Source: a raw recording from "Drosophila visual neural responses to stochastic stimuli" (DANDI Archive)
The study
The authors altered ion channel expression in single neuron types of the fly motion-detection circuit and asked how the timing of excitatory and inhibitory inputs relates to speed tuning. T4 cells respond to moving light edges; Tm3 is one of their excitatory inputs. The collection includes Tm3 recordings from manipulated flies and controls.

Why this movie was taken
It is one recording of many, not chosen for what it shows, and may be uneventful. Two-photon imaging (930 nm) of Tm3 neurons in the optic lobe of a living female Drosophila expressing the bacterial sodium channel NaChBac in Tm3. GCaMP6f brightens as calcium rises. One greyscale fluorescence panel; no structures are labelled. The session used visual stimuli, but what was shown in this clip, and when, is not stored. Clip time 0 to 59.69 s, 195 frames, about 0.31 s apart, each averaging 4 raw frames (3983-4762 of 11577), so faster changes are blurred. Times assume 13 Hz; the series header says 3 Hz, taken to be an error. Frames appear already motion-corrected, which can leave black margins and jumps; stripes or uniform flicker are probably stray stimulus light. 1 px smoothing, fixed contrast, no bleaching correction, scale unknown, orientation possibly rotated or mirrored.

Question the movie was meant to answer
How does calcium in Tm3 neurons expressing NaChBac vary over time during a visual stimulation session, and where in the field?

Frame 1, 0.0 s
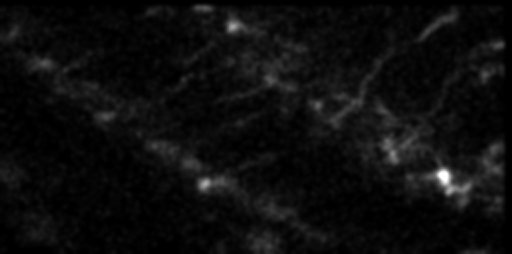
Tm3 neurons are columnar cells of the fly's medulla. In other work, their distal branches (layers M1 and M5) receive glutamate from the lamina cell L1 and their outputs lie in layers M9/10 [PMC6845231]. L1's glutamate inhibits its targets, so when light rises and L1 hyperpolarizes, Tm3 is released from inhibition and depolarizes. Calcium then enters and drives acetylcholine release onto T4 dendrites, and Tm3 axons continue to the lobula. NaChBac, a slowly inactivating voltage-gated sodium channel, was added to amplify and prolong depolarization, but it need not do so here: in fly Kenyon cells it reduced excitability and calcium responses [PMC12487611]. GCaMP6f reports calcium, not the sodium current itself.

The neurons here form two roughly parallel bands of arbors bridged by thin, aligned neurites, as expected for columns crossing medulla layers. The band reached by long processes from the edge is probably the distal arbor, with those processes perhaps leading toward cell bodies or the outermost arbors. The smoother opposite band is probably the axon terminals. No layer is marked, so the reverse orientation is possible.

Most arbors are dim, while one distal swelling and its short branch are far brighter, with a smaller bright spot in the terminal band. This could mean locally high calcium in one cell, or simply more indicator or a thicker process in focus. One frame gives no baseline, so only changes over time can separate these.

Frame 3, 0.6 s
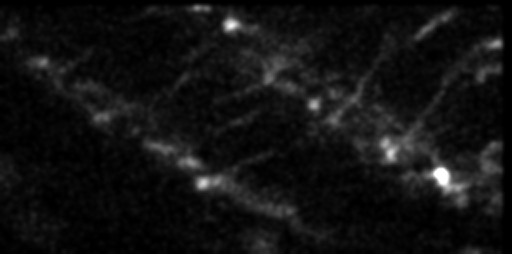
Calcium probably rises across several Tm3 columns by 0.6 s, in both the distal and terminal bands. From 0.3 to 0.6 s the neighbouring two-lobed swelling gains more than half, a small distal bouton more than doubles, and the terminals gain between about a third and the double of their level, all in one step. The faint patches beyond the terminals hold their level, so neither added stray light nor a general gain in signal explains it. Release of Tm3 from L1 inhibition could produce such a shared depolarization, though neither voltage nor stimulus is recorded.

Focus contributes. The arbors dim and blur slightly at 0.3 s, when the two-lobed swelling merges into one patch, then sharpen again, and short branches change shape. Calcium can brighten a neurite but cannot rearrange its branches in a third of a second, so the brain probably moved slightly through the focal plane, which in-plane motion correction cannot undo.

The brightest distal swelling is already bright at 0.0 s and gains about a third, so it responds with the others from a level that may itself be raised. Its display is clipped at the core, which hides part of the gain.

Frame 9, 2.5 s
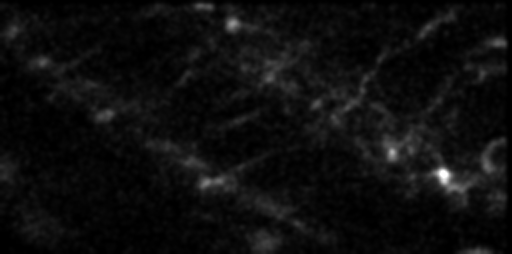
Tm3 calcium probably declines across several columns between about 1.2 and 2.5 s, after a peak that the terminal arbors reach only at 1.2 s. The terminals then lose about half their signal, unevenly, while the brightest distal swelling shrinks but loses only about a fifth. A fall over about a second would suit a transient part of the response ending while input to the swelling continues. L1 partly resuming its inhibition, NaChBac inactivating or calcium being cleared could each contribute, but no stimulus timing or voltage is available to test this.

Two of the faint patches beyond the terminals barely change, so a general loss of light is unlikely. Focus did not stay steady, however. The small distal bouton loses more than half and the two-lobed swelling becomes a single peak, while a curved process at the edge beyond the distal band sharpens into an arc and a thin neurite leaving the terminals can be followed farther. Opposite changes in neighbouring structures point to movement in depth, which probably explains part of the dimming.

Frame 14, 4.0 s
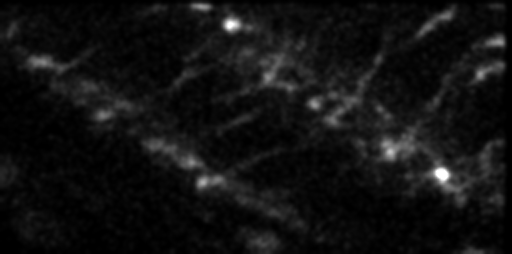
Calcium probably rises again across several Tm3 columns here. After a low point at about 2.8 s, the distal arbors and the processes toward the presumed cell bodies brighten by 3.1 s and stay bright. The terminals nearest in line with the bright swelling rise in the same step, by about a third, so the two bands respond together within one averaged frame. Terminals farther along only flicker and blur until 3.4 s, then brighten along much of the band by 4.0 s, as do the distal bouton and the central branched arbor.

The brain still shifts in depth, but the curved edge process offers a rough check. It forms a similar arc at 2.5 and 3.7 s and is broken up at 2.8 and 4.0 s, and in both pairs the distal swellings are as bright or brighter later. Faint patches beyond the terminals change little, which argues against added stray light.

Release from L1 inhibition could produce such a shared rise, though the stimulus is unknown. The later brightening of the far columns is too slow for voltage spreading along a Tm3 axon, so those columns probably received input later, or focus returned there.

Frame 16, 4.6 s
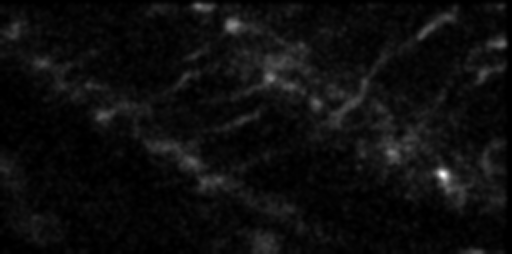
Calcium probably falls across several Tm3 columns, ending the shared rise at 4.0 s and, in the brightest distal swelling, a high signal held since the start. Both bands dim by 4.3 s while focus is fairly similar, with the edge process still broken rather than arc-shaped. Two faint patches beyond the terminals do not dim, so a general loss of light is unlikely. The decline continues to 4.6 s in both bands: the terminals in line with the swelling lose about half of their signal, and the swelling about two fifths, while the mid terminals drop mainly in the first step.

The later step is harder to read in detail. The edge process returns to an arc and one process toward the presumed cell bodies becomes continuous while its neighbour fades, so depth has shifted.

A fall over about half a second is compatible with calcium clearance as read by GCaMP6f once input stops. L1 inhibition returning or NaChBac inactivating could end the input, though neither is measured. Because both bands fall together, the end of a common drive is likelier than a change in one compartment. The swelling is still the brightest structure, but it is still falling, so this interval does not give its resting level.

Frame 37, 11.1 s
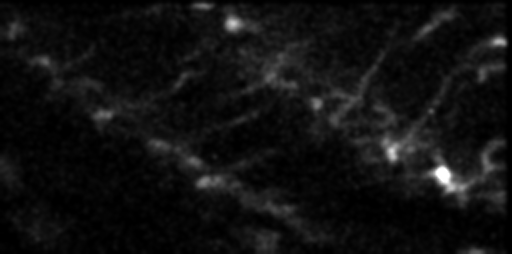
Calcium rises abruptly in Tm3 at 9.2 s, in both bands at once. The brightest swelling falls to a low near 5.8 s and only partly recovers, while the terminals in the middle of their band wax between about 6.5 and 8.0 s on their own. From 8.9 to 9.2 s the swelling and its neighbour then brighten by about 70–90%, the bouton farther along the distal band by about 80%, and the terminals nearest in line with the swelling double. The faint patches beyond the terminals do not change, so neither stray light nor a general gain in signal explains the step.

The columns then part. By 10.8 s the bouton and the far terminals have faded and the near terminals have lost about half of their peak, while the swelling and its neighbour stay high through 11.1 s.

A depolarization shared by many columns, sustained only in some of them, would fit visual input that covers several receptive fields at first and keeps driving a few. NaChBac could prolong it, but voltage is not measured.

Movement in depth still contributes: a neurite now appears to join the swelling to the curved edge process, and another process becomes continuous. That apparent link weakens the edge process as a focus check, since its brightness may itself follow calcium.

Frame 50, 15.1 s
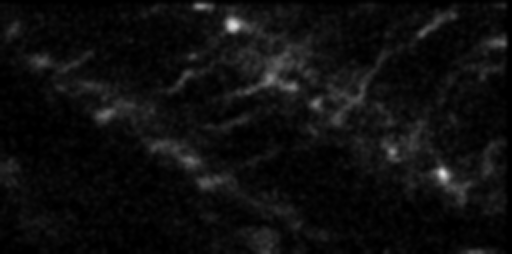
Calcium in the brightest distal swelling and its neighbour probably stays high until about 14.2 s, then falls within about a second. Both waver on the way, dipping at 11.7 s as branch shapes change, which looks like movement in depth, and peaking near 12.6–12.9 s, when the distal bouton and some terminals also brighten. From 14.2 to 15.1 s the swelling loses about two fifths and the neighbour half.

Other columns do the opposite as the plateau ends. The distal bouton, the small bouton beside the central branched arbor and that arbor itself reach their highest level of the interval around 14.2–15.1 s, so a general loss of light is unlikely. Depth shifts too: the process toward the presumed cell bodies nearly vanishes by 15.1 s, the curved edge process fades and some bridging neurites become clearer. The split is still too large to be focus alone, and different columns are probably diverging in calcium.

The bright phase has lasted about five seconds. NaChBac need not explain it: Tm3 in an unmanipulated fly from the same collection holds its signal up for about as long, so a visual input of that duration is the simpler reading.

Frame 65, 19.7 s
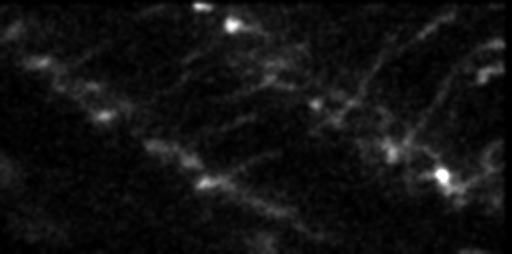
Calcium in Tm3 probably stays low for nearly four seconds, then jumps in both bands at about 19.4 s. The brightest swelling, its neighbour and most terminals remain weak from about 15.5 s, while the distal bouton flashes briefly at 18.5 s. At 19.1 s the far terminals and the near terminal spot start to brighten while the swelling gains little. One averaged frame later the swelling nearly doubles, its neighbour gains strongly and the near terminals reach their peak, so the two bands rise almost together.

The faint patches beyond the terminals also brighten by about a quarter or a little more, so some added light or scatter is possible. It cannot explain the swelling, which more than doubles while the central branched arbor gains only about a quarter.

Renewed depolarization, perhaps driven by visual input and shaped by NaChBac, could produce this abrupt rise, but stimulus and voltage are unknown. A terminal lead of one frame need not mean the terminals depolarized first, since different columns, focus and local calcium handling could all produce it.

Depth probably contributes: a process toward the presumed cell bodies and a thin branch linking the swelling to its neighbour become clear at 19.7 s. If that link is real, the two may belong to one cell, not separate columns.

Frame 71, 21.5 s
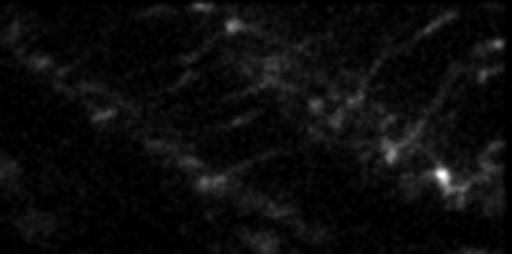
Calcium in Tm3 declines unevenly over these two seconds: the shared onset peak ends, but the brightest distal swelling and its neighbour stay raised. The far terminals and the distal bouton fade from 20.0 s and are back at a low level by 21.5 s. The terminals nearest in line with the swelling lose well over half of their rise. The swelling drops by about a fifth and levels off at roughly twice its earlier low, and its neighbour changes little more. The processes toward the presumed cell bodies and the bridging neurites stay traceable for most of the interval, so depth changes less than before, and the faint patches beyond the terminals fall only slightly.

A peak that relaxes in some columns and a plateau in others would suit input that continues for the columns of the swelling and ends, or adapts, elsewhere. L1 inhibition returning, NaChBac inactivating or calcium clearance could each shape the decline, and none is measured.

The thin link between swelling and neighbour reappears in most frames, so it is probably a real neurite, though overlapping processes could still mimic a connection.

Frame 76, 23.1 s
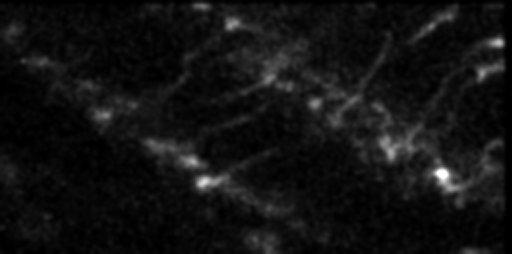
Calcium in Tm3 probably rises again across several columns, mostly in the last 0.6 s of this interval, while the brightest distal swelling is still raised from its surge at 19.4 s. A few terminals brighten at 22.2 s but slip back by 22.5 s, so that first step may be flicker or focus. From 22.5 to 23.1 s, the terminals in the middle and near part of their band brighten by half or more, along with the bridging neurites, the central branched arbor and processes toward the presumed cell bodies.

Two of the faint patches beyond the terminals do not brighten with them, arguing against stray light. The third, beyond the responding terminals, gains about two fifths and may contain responding processes.

The swelling gains less than a fifth and its neighbour about a quarter. Display clipping may hide part of the rise at the swelling's core. Columns that had relaxed are thus joining columns that stayed active.

Renewed release from L1 inhibition could depolarize these columns, though neither stimulus nor voltage is measured. Depth still shifts: one process toward the cell bodies is nearly continuous at 22.5 s and broken by 23.1 s, so sharper focus probably accounts for part of the terminals' gain.

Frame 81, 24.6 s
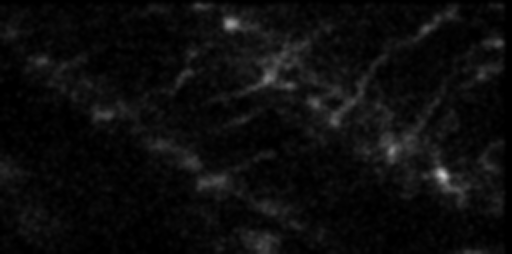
Calcium in Tm3 probably falls across several columns, ending the shared rise within about 1.5 s, and the terminals decline before the distal arbors. The terminals hold until 23.4 s, then fade steadily. The brightest distal swelling and the process near the distal bouton stay strong until 24.0 s, and the swelling drops mainly between 24.3 and 24.6 s. Display clipping could hide an earlier decline at its core.

The edge process and the neurites near the swelling look similar at 23.1 and 24.3 s, suggesting similar depth, yet the terminals are clearly dimmer at 24.3 s. The faint patches beyond them persist, so a general loss of light is unlikely. Calcium clearance after depolarization ends would fit, with faster clearance or a smaller calcium load in the terminals a possible reason for their lead.

The last step is less certain: a process toward the presumed cell bodies becomes continuous and the central arbor stays sharp while the swelling dims, so depth probably shifts again.

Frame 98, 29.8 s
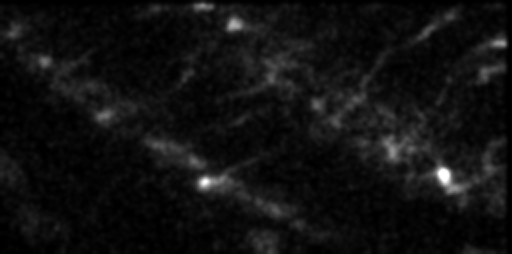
Calcium in Tm3 probably stays low for about four seconds, then rises in two steps, ending in a strong surge in both bands. Most arbors dim by 25.5 s; the far terminals and distal bouton recover slightly around 26.2–26.8 s, but most arbors are weakest around 28.0 s. At 28.6 s the bouton and far terminals brighten while the brightest distal swelling gains only modestly. Between 29.2 and 29.5 s that swelling jumps by more than half within one averaged frame and the near terminal spot rises with it. By 29.8 s the neighbour has joined them, while the bouton has slipped back and the central arbor stays dimmer than at 24.6 s.

The near terminals and the swelling therefore rise together, as at 19.4 s. The bouton and far terminals brighten about a second earlier and may belong to columns that see the input first, or may follow activity of their own.

Two of the faint patches beyond the terminals do not brighten, and the third gains much less than the swelling, arguing against stray light. Depth may add to the surge, since the swelling's branch again appears to reach the edge process, as at 11.1 s. NaChBac could enlarge such a response, but voltage is not measured.

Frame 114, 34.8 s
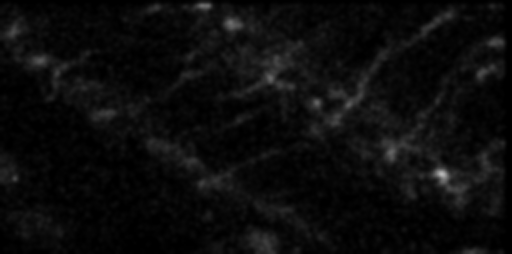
Calcium in the brightest distal swelling probably stays high for nearly five seconds after the surge, then falls by half between 34.2 and 34.8 s. The near terminals follow a different shape rather than a shorter one: their onset spot loses much of its peak by 30.8 s, recovers partly around 32–33 s and stays above its earlier low until they fall with the swelling at 34.5 s. The mid terminals, the small distal bouton and the central arbor are strongest around 32.6–33.2 s, late in the plateau. Clipping may hide changes in the swelling's core.

A plateau of about five seconds, like those ending near 14.5 and 24.4 s, suggests input that lasts as long. Neither slow local clearance nor NaChBac is needed: Tm3 in an unmanipulated fly from the same collection shows plateaus of similar length. At 34.8 s the swelling and neighbour are dim although the processes toward the presumed cell bodies stay traceable and the patches beyond the terminals change much less, so falling calcium is likely. A terminal-side branch sharpens, so depth may add to the drop.

At 30.8 and 33.8 s, one such process seems to meet both the neighbour and the thin link to the swelling, supporting a single cell, though overlap remains possible.

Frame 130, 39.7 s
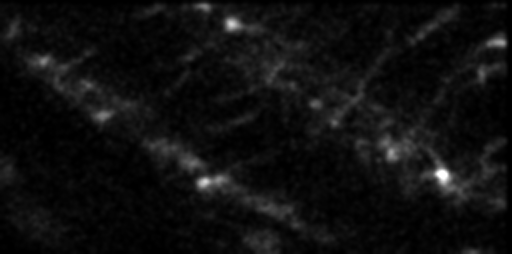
Calcium in the brightest distal swelling and its neighbour probably stays low for about four seconds, then surges between 39.1 and 39.7 s together with the near terminal spot. Just before, the far terminals produce their own strong flash: they climb unevenly from a low at 35.4–35.7 s and peak at 39.1 s at about twice their level of a second earlier, with the distal bouton also bright. By 39.7 s this far signal has nearly halved, while the swelling, which had its low at 38.2–38.8 s, has more than doubled.

The swelling has now surged at about 9.2, 19.4, 29.5 and 39.5 s. This regular 10 s spacing favours a repeating visual stimulus driving these columns, and Tm3 in an unmanipulated fly from the same collection shows the same period, so NaChBac does not set the rhythm. The stimulus record is missing, so its nature remains a guess.

Two faint patches beyond the terminals do not brighten, and the central arbor stays dim, so stray light is unlikely. The third patch, beyond the responding terminals, brightens with the surge and may contain responding processes. The link from swelling toward neighbour reappears with the surge, perhaps because calcium rises in it, though a process toward the cell bodies breaks up, so depth also shifts.

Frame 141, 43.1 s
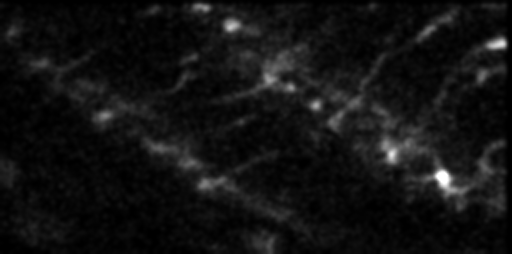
Calcium in the brightest distal swelling probably stays high for more than three seconds after the surge, as in the plateaus after 9.2, 19.4 and 29.5 s, while the near terminals relax sooner from their onset peak.

The terminals, bouton and central arbor dim at 40.3 s and recover by 41.2–41.5 s, but the swelling does not dim with them. The neurites blur and then sharpen, so focus probably explains part of that dip in the other arbors. The near terminals then lose nearly half of their signal through 42.5 s, while the mid terminals and the distal bouton fade only partly and the central arbor is brighter by 43.1 s. Input that continues mainly to the columns of the swelling, with others joining late in the plateau, would produce this split. Faster clearance in the terminals is possible but less needed. Depth probably contributes, because a bridging neurite sharpens beside the dim terminals.

From 40.9 to 41.8 s, a process from the presumed cell-body side runs directly to the neighbour. It may be the neighbour's own process, so the single-cell idea remains unsettled.

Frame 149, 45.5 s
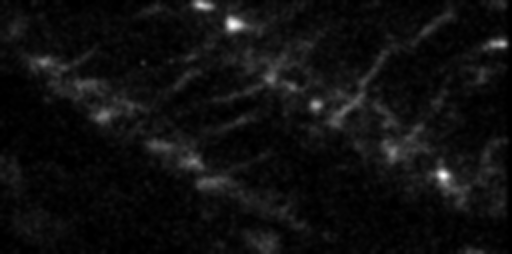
Calcium in the brightest distal swelling probably falls from its plateau here, beginning about four seconds after the surge, and more gradually than after 29.5 s, when half was lost within a second. The swelling and its neighbour are strong at 43.4 s, then shrink and dim over more than two seconds, and the swelling is still above its earlier low at 45.5 s. Input that ends gradually or a lingering response would suit this. NaChBac current could contribute, but it is not measured.

The terminals and central arbor dim by 44.0–44.3 s, but at 44.6–44.9 s the terminals, the distal bouton, the small bouton beside the central arbor and the central arbor brighten, and the terminals and distal bouton largely hold while the swelling keeps fading. This split argues against a general loss of light and probably means that calcium rises in other columns as the swelling's response ends. Depth also contributes, since the edge process and the swelling's side branches fade by 45.5 s while bridging neurites stay clear.

At 43.4 s the thin link arches from the swelling to the base of the process reaching the neighbour, again suggesting one cell, though overlap is still possible.

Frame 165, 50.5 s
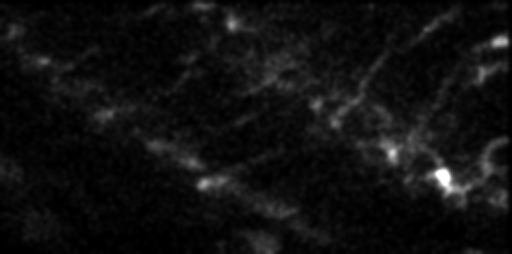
Calcium probably surges again in the brightest distal swelling between 48.9 and 49.5 s and stays high through 50.5 s, with its neighbour gaining more slowly. This surge falls about 10 s after the last, strengthening the case for a repeating stimulus, although its timing remains unrecorded.

Other columns are active while the swelling is low. The terminals farthest from it are bright at 45.8–46.2 s and again at 46.8–47.1 s, on either side of a dimmer moment at 46.5 s. The distal bouton brightens at 47.1 s, is strongest at 48.0–48.6 s, and both have fallen back by 49.2 s. The near terminal spot rises with the swelling while those far columns stay dim. Column position therefore probably matters more than a difference between terminals and distal arbors: different columns could receive visual input at different times.

The edge process forms similar arcs at 48.9 and 49.5 s, and two faint patches beyond the terminals do not brighten, so focus or stray light alone is unlikely. The third patch, beyond the responding terminals, brightens with the surge. By 50.5 s the swelling connects visibly to the edge process and, through the thin link, toward the neighbour, perhaps as calcium fills these neurites, though depth may contribute.

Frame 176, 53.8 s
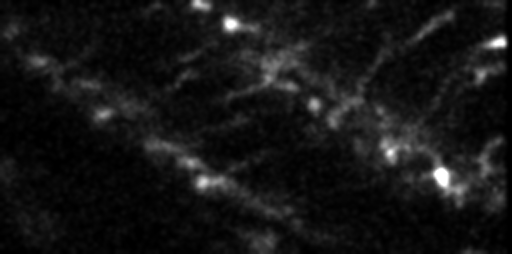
Calcium in Tm3 probably rises again across several columns between 52.6 and 53.8 s, while the brightest distal swelling is still on its plateau. Before that, the terminals fade by 51.1 s and stay low, whereas the swelling stays bright with fluctuations. The central arbor and the farthest terminals strengthen first, at 52.9 s, and the neighbour peaks with them; after a partial drop, the distal boutons and most terminals gain mainly by 53.8 s. The patches beyond the terminals rise no higher than earlier in the plateau, arguing against stray light.

Similar rises in the central arbor and mid terminals came near 4, 14, 23.4, 33 and 45 s, about three and a half to five and a half seconds after a swelling surge where one was seen, so they recur late in the plateau. A repeating stimulus whose content changes or moves could drive different columns at different times, with NaChBac perhaps enlarging each response.

Depth contributes to the last step, since the process reaching the neighbour is continuous at 53.2 s but broken by 53.8 s.

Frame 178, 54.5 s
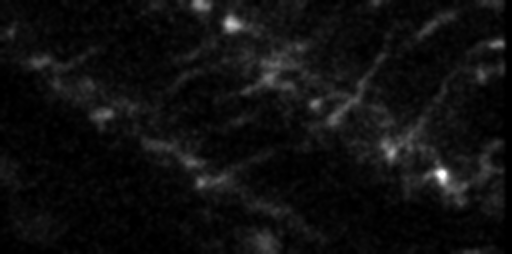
Calcium in Tm3 probably falls across several columns, ending both the shared rise at 53.8 s and the brightest swelling's plateau, about five seconds after its last surge. The terminals and the swelling already lose brightness by 54.2 s, while the distal bouton and central arbor largely hold until then and dim by 54.5 s. The patches beyond the terminals change much less, arguing against a general loss of light. Similar declines came near 14.5, 24.4, 34.5 and 45 s, so the falls as well as the surges recur about every 10 s, with roughly half of each cycle spent high. This favours a repeating stimulus that is on for about five seconds and whose end or change lets calcium clear. NaChBac may shape the fall, but it is not recorded.

Depth shifts too: processes toward the presumed cell bodies and a bridging neurite become continuous as the swellings dim, so part of the drop is probably focus. At 54.2 s the link from the swelling meets the base of the process serving its neighbour, again favouring one branched cell, though overlap remains possible.

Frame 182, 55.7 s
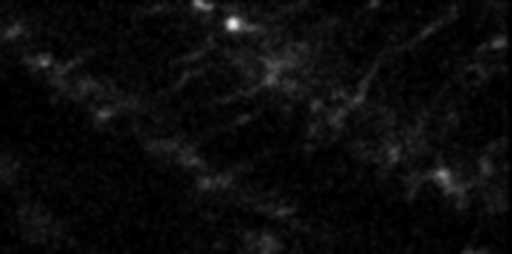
Calcium in the brightest distal swelling and its neighbour probably keeps falling as their response ends. The swelling dims mainly by 55.4 s and then levels off, while the neighbour and the process reaching it almost disappear. The fall takes about a second in all, as it does in Tm3 of an unmanipulated fly from the same collection, so calcium clearance and the indicator after input ends are enough to explain it, and a slowly closing NaChBac current is not required.

Other columns do not follow. The distal bouton brightens to a peak at 55.4 s and is still well up at 55.7 s, and the central arbor changes less. The terminals dip at 54.8 s, partly recover at 55.1 s, then fade by 55.7 s. This split argues against a general loss of light, but a side branch of the swelling becomes clearer at 55.7 s, so depth also shifts.

The bouton now outshines the swelling, so the swelling has no exceptional resting signal: much of its brightness comes from its responses.

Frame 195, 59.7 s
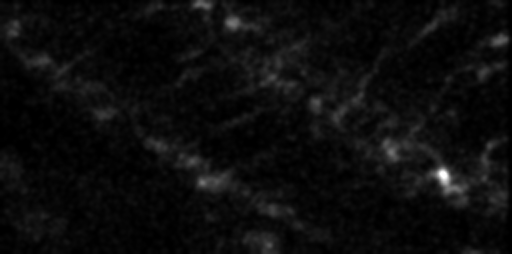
Calcium probably begins to surge again in the brightest distal swelling by 59.7 s, the sixth such rise at roughly 10 s spacing, so these columns most likely follow a repeating stimulus. Most arbors are weakest at 57.8 s. At 58.5 s the distal bouton, the far terminals and the swelling brighten together; the bouton and far terminals then fade, while the swelling ends at about twice its low, with smaller gains in its neighbour and the near terminal spot. The recording stops before the plateau that followed earlier surges.

The near terminals and swelling again rise together while far columns in both bands fade, which supports column position, rather than terminals leading distal arbors, as the main source of the different timing.

Two of the faint patches beyond the terminals change little, so stray light is unlikely; the edge process and the link toward the neighbour become clearer at the end, through calcium, depth or both.

Local light-driven depolarization would fit. Tm3 in an unmanipulated fly from the same collection shows the same 10 s rhythm, so the rhythm is not a product of NaChBac, and one clip cannot show whether the channel changes response size. The period, and all arguments from speed, also depend on the assumed frame rate.

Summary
Tm3 neurons carry light-increment signals from the distal medulla to T4. In other work, a light rise relieves them of L1's glutamatergic inhibition; they depolarize, calcium enters and they release acetylcholine. NaChBac was added to raise their excitability, though in fly Kenyon cells it lowered it [PMC12487611]. The movie reports only calcium.

The brightest distal swelling alternated between about five seconds high and five seconds low. It rose through half height at about 9.1, 19.3, 29.4, 39.4, 49.1 and 59.6 s and fell at 4.4, 14.6, 24.4, 34.5, 45.2 and 54.5 s. It was already high at 0.0 s, which fits the rhythm. Its neighbour and the terminals nearest in line rose with it. The central arbor and mid terminals gained late in each high phase. The far terminals and the distal bouton were active at other times, including the low phases near 39 and 46–48 s.

A repeating visual stimulus of about five seconds is the likeliest cause. Tm3 in an unmanipulated fly from the same collection shows the same 10 s period, similar plateaus and similar falls, so none of these can be credited to NaChBac. Brain movement in depth altered many frames, so small or brief changes remain uncertain.

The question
The movie answers this partly. Calcium signal varies with a 10.0 s period (about 43 s if the 3 Hz header is right), roughly doubling on the display in the swelling and its neighbour, with clipping hiding more. The rhythm is local: it spans both bands around the swelling, weakens along them, and is nearly absent in the far terminals and bouton. In the control and in another NaChBac fly, by contrast, nearly all arbors follow the rhythm. At 45.5 s the bouton and far terminals are bright while the swelling is fading, so a uniform change in light cannot explain the pattern. Missing stimulus times, depth shifts and clipping prevent firm amplitudes or latencies. One clip per fly cannot isolate NaChBac's effect on response size.

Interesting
1. Only part of the field follows the 10 s rhythm, and it includes both bands. A stimulus covering only some receptive fields, or suppressed or unhealthy columns elsewhere, could do this. Confident in the pattern, low confidence in the cause. Map receptive fields, then move the stimulus: the responding patch should move.

2. The near terminals peak at onset and relax within about two seconds, while the swelling holds. In the control fly the two bands share one time course, so different columns are likelier than different compartments here. Moderate to low confidence, because focus differs. Label single Tm3 cells and image both compartments with a calcium-insensitive marker. In other work, five-second full-field flashes gave transient Tm3 responses [PMC6845231], so a sustained plateau hints at a stimulus that keeps changing.

3. A thin link repeatedly joins the swelling to its neighbour, and the two brighten together. One branched cell may supply both, so they need not be independent columns. Low confidence, because overlapping processes could mimic it and a shared stimulus would also synchronize them. Sparse multicolour labelling with a high-resolution stack would show continuity.

